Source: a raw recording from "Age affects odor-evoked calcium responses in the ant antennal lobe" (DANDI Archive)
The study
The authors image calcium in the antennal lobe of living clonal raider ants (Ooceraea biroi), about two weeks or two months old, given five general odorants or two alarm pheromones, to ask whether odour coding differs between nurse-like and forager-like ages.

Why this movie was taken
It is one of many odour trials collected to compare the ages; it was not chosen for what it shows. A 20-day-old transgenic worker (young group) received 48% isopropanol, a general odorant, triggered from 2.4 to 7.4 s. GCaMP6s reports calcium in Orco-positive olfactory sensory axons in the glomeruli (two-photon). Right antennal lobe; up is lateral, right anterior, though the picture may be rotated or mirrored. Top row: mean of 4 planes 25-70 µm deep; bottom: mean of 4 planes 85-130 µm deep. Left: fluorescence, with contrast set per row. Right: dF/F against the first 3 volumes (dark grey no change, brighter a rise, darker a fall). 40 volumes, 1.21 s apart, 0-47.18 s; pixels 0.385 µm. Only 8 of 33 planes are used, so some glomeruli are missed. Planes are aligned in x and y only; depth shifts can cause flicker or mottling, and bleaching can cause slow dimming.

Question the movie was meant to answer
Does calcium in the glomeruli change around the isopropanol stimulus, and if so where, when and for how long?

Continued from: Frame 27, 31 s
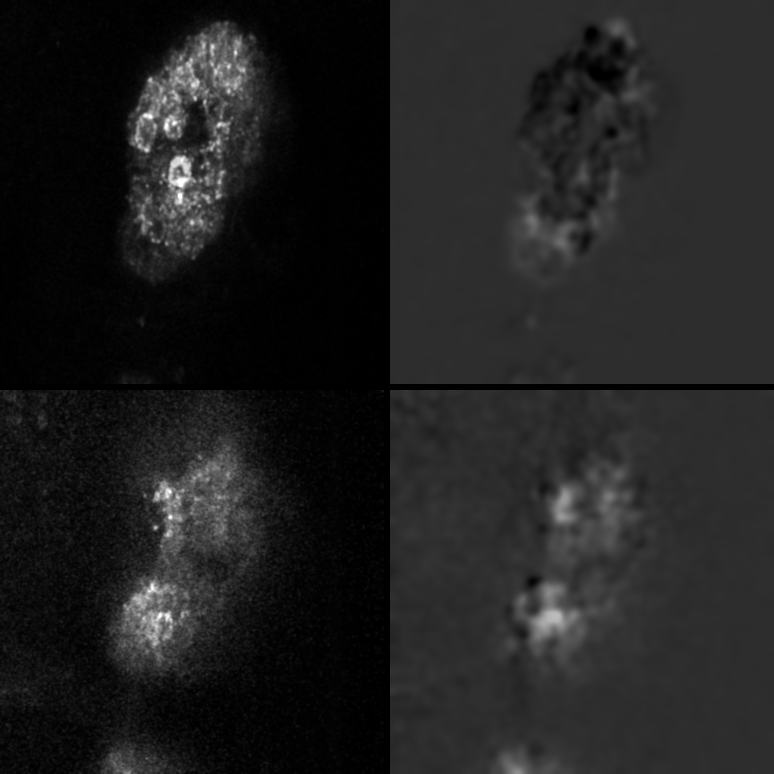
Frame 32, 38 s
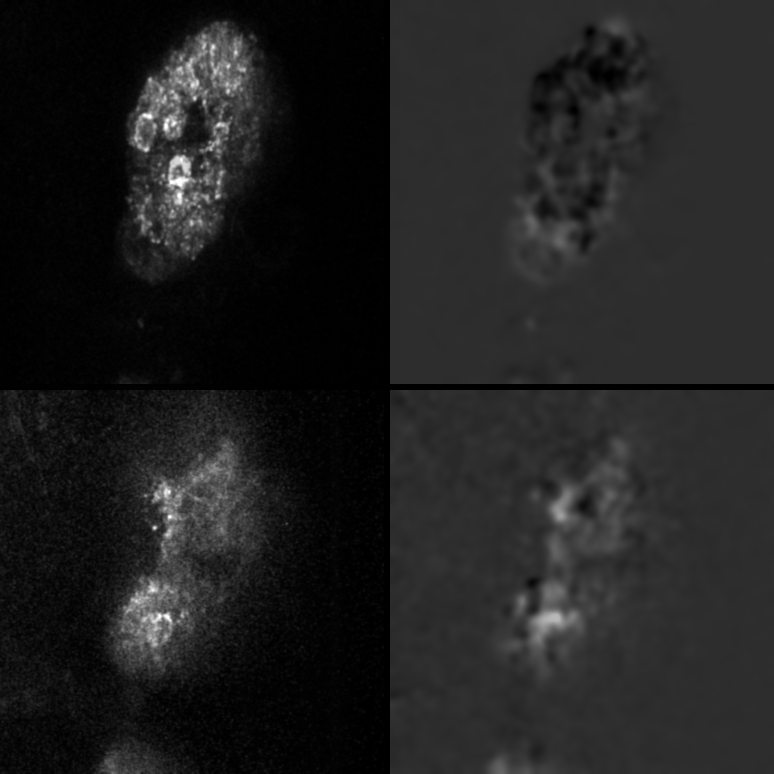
The lobe is now nearly still, and the isopropanol response has faded to a weak remnant without any convincing new calcium response. The shallow rims keep their places. The deficit among them lightens and darkens between volumes, strongest medially at 35 s and partly eased a volume later, so it gives no clear trend of inhibition or bleaching. Only posterior medial glomeruli remain about 20% above baseline.

The deep medial cluster stays about 16-26% above baseline, dipping briefly at 34 s, with fixed losses alongside its core. About 30 s after the trigger ended, this could be the last of a slowly decaying odour response: the same cluster was still 10-20% raised at this time in another isopropanol trial. Small persistent losses beside it show that slight misalignment contributes too. Tissue beyond the lobe slowly dims towards its baseline.

Deep and lateral, a small loss just anterior to the bright axon cluster deepens from 33 to 38 s while the axons around it stay raised. Falling calcium in one glomerulus is possible, but a small shift bringing a poorly labelled core or gap into these planes would look the same.

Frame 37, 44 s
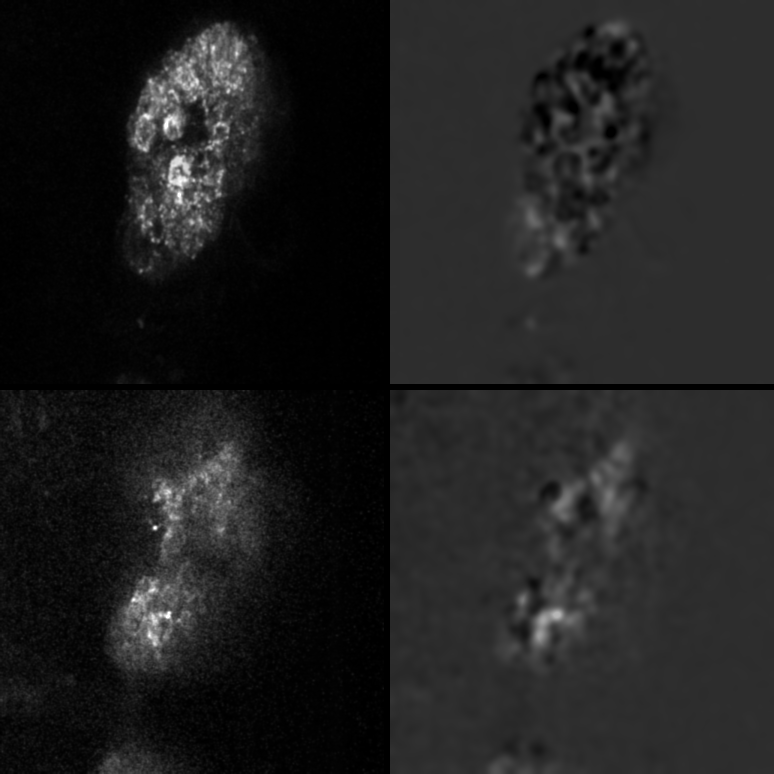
The brain probably keeps creeping in depth, and no glomerulus shows a convincing new calcium response more than 36 s after the trigger ended. In the shallow lobe, the ringed glomerulus partly fills its core by 44 s. The broad deficit breaks into fine, interleaved rises and losses among the rims, as expected when labelled rims move slightly against their baseline positions. Bleaching alone would dim the rims without making this pattern.

Deeper, a compact loss develops at 39 s on the posterior side of the lateral axon cluster and persists, while the anterior loss I followed to 38 s weakens and returns. That makes steady silencing of that anterior glomerulus less likely. The axons just anterior to these losses brighten modestly; a local calcium rise is possible, but their neighbours shift too.

The deep medial core, now only about 15-20% above baseline on average, narrows from a band into a hook. A trace of the decaying isopropanol response could remain, but with the shallow rims now visibly drifting, displaced anatomy may account for much of this small residue.

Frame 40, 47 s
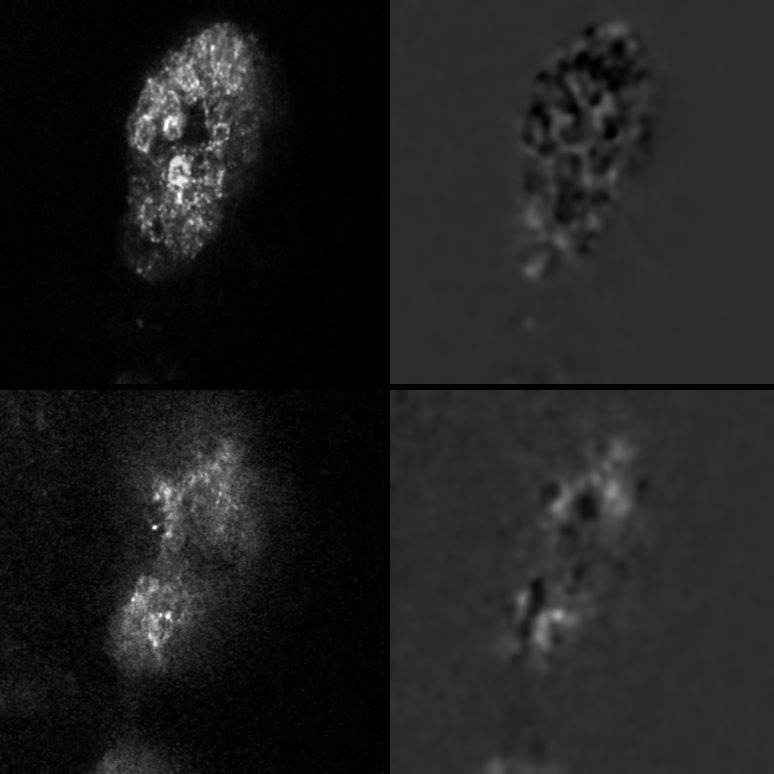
The lobe ends the recording close to still but slightly away from its starting position, and no glomerulus shows a convincing new calcium response. Deep lateral axons brighten at 45 s, then ease slightly. The loss just posterior to them weakens in that same volume and returns, darker, by 47 s, more like small movements than one glomerulus being silenced. In the medial cluster, the hook-shaped rise persists while the losses beside it join into a narrow strip between raised axons, as expected if labelled rims are displaced from their baseline positions. Shallow rims stay sharp amid mottled deficits, to which bleaching may add.

For the original question, isopropanol most likely raised calcium at both depths: in two groups of shallow glomeruli from 4-5 s, and in deep axons that stayed strongly raised well after the odour. The deep medial cluster kept more than half its greatest rise until about 29 s, roughly 22 s after the trigger ended, and is now only about 12% above baseline. What remains could be a last trace of the response or displaced anatomy. The 7 s volume alone hides the signal completely.

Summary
Ant olfactory sensory neurons send axons into the antennal lobe's glomeruli. GCaMP6s reports calcium in the Orco-positive axons, which is the lobe's input. At rest (0 s), labelled axons formed rims around dim cores. At 4-5 s, with isopropanol on, two shallow patches brightened most, one lateral to the unlabelled gap and one at the medial end, within a weaker rise across most of the lobe and its deep axons. From the deep planes at 6 s to the shallow planes at 8 s, the brain was displaced in depth, and at 7 s different glomeruli filled the planes. The shallow anatomy was nearly back by 10 s and matched rest by 11 s.

Shallow rises then faded, mostly by 24 s, though posterior medial glomeruli stayed raised longer. The deep medial cluster held 60-90% above baseline from 8 to 22 s, with a second maximum near 19 s, then declined to about 12% by 47 s. A second, smaller displacement at 28 s reversed within about one volume. The lobe later crept slightly, ending with mottled dF/F and no convincing new response.

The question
Yes: calcium most likely rose in many sensory axons, tentatively from 3.6 s in the gap-side patch and clearly by 4.8 s, during the stimulus. The shallow gap-side patch reached about 54% above baseline and the medial patch about 58%, both falling after the odour. The deep medial cluster reached about 90% and stayed above half its greatest rise until about 29 s, roughly 22 s after the trigger ended. Another isopropanol trial of this ant, without displacement, showed the same regions and slow deep decay; trials in two other young ants also showed prolonged deep rises, but this ant's propionic acid trial showed none. That makes a lasting depth offset an unlikely main cause. GCaMP6s decay alone is too fast, so residual odour or continued firing probably sustained the signal; the movie cannot separate them. The 7 s volume is unreadable, individual glomeruli cannot be named, deficits do not establish inhibition, and unsampled planes may hide responses.

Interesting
First, the brain made two fast-out, fast-back displacements, at 7 and 28 s, only the first near the odour. Another trial of this ant had one at 33-37 s, long after its odour, and the other isopropanol trial had none. Spontaneous muscle contraction or haemolymph pumping is therefore plausible. I am confident about displacement, but not its cause. Filming mouthparts and antennae during blank and odour trials, with a calcium-independent label, would test this.

Second, the brightest shallow ring just medial to the gap showed little rise at 4-5 s, or in the other isopropanol trial. Its sensory axons may be denser, express more reporter or hold more resting calcium, and their receptor may not detect isopropanol. The brightness is clear; the tuning is a guess. An odour panel, axon counts and a co-expressed reference fluorophore could separate these.

Third, labelled tissue lies beyond the lobe's medial end. It brightened in the deep planes after isopropanol even in a trial without displacement, but in the propionic acid trial only during a brief displacement, so it probably responds to odour as well as moving. Its place toward the midline makes the opposite antennal lobe a good guess; its identity is uncertain. A full-depth stack with antibody staining or axon tracing would identify it.

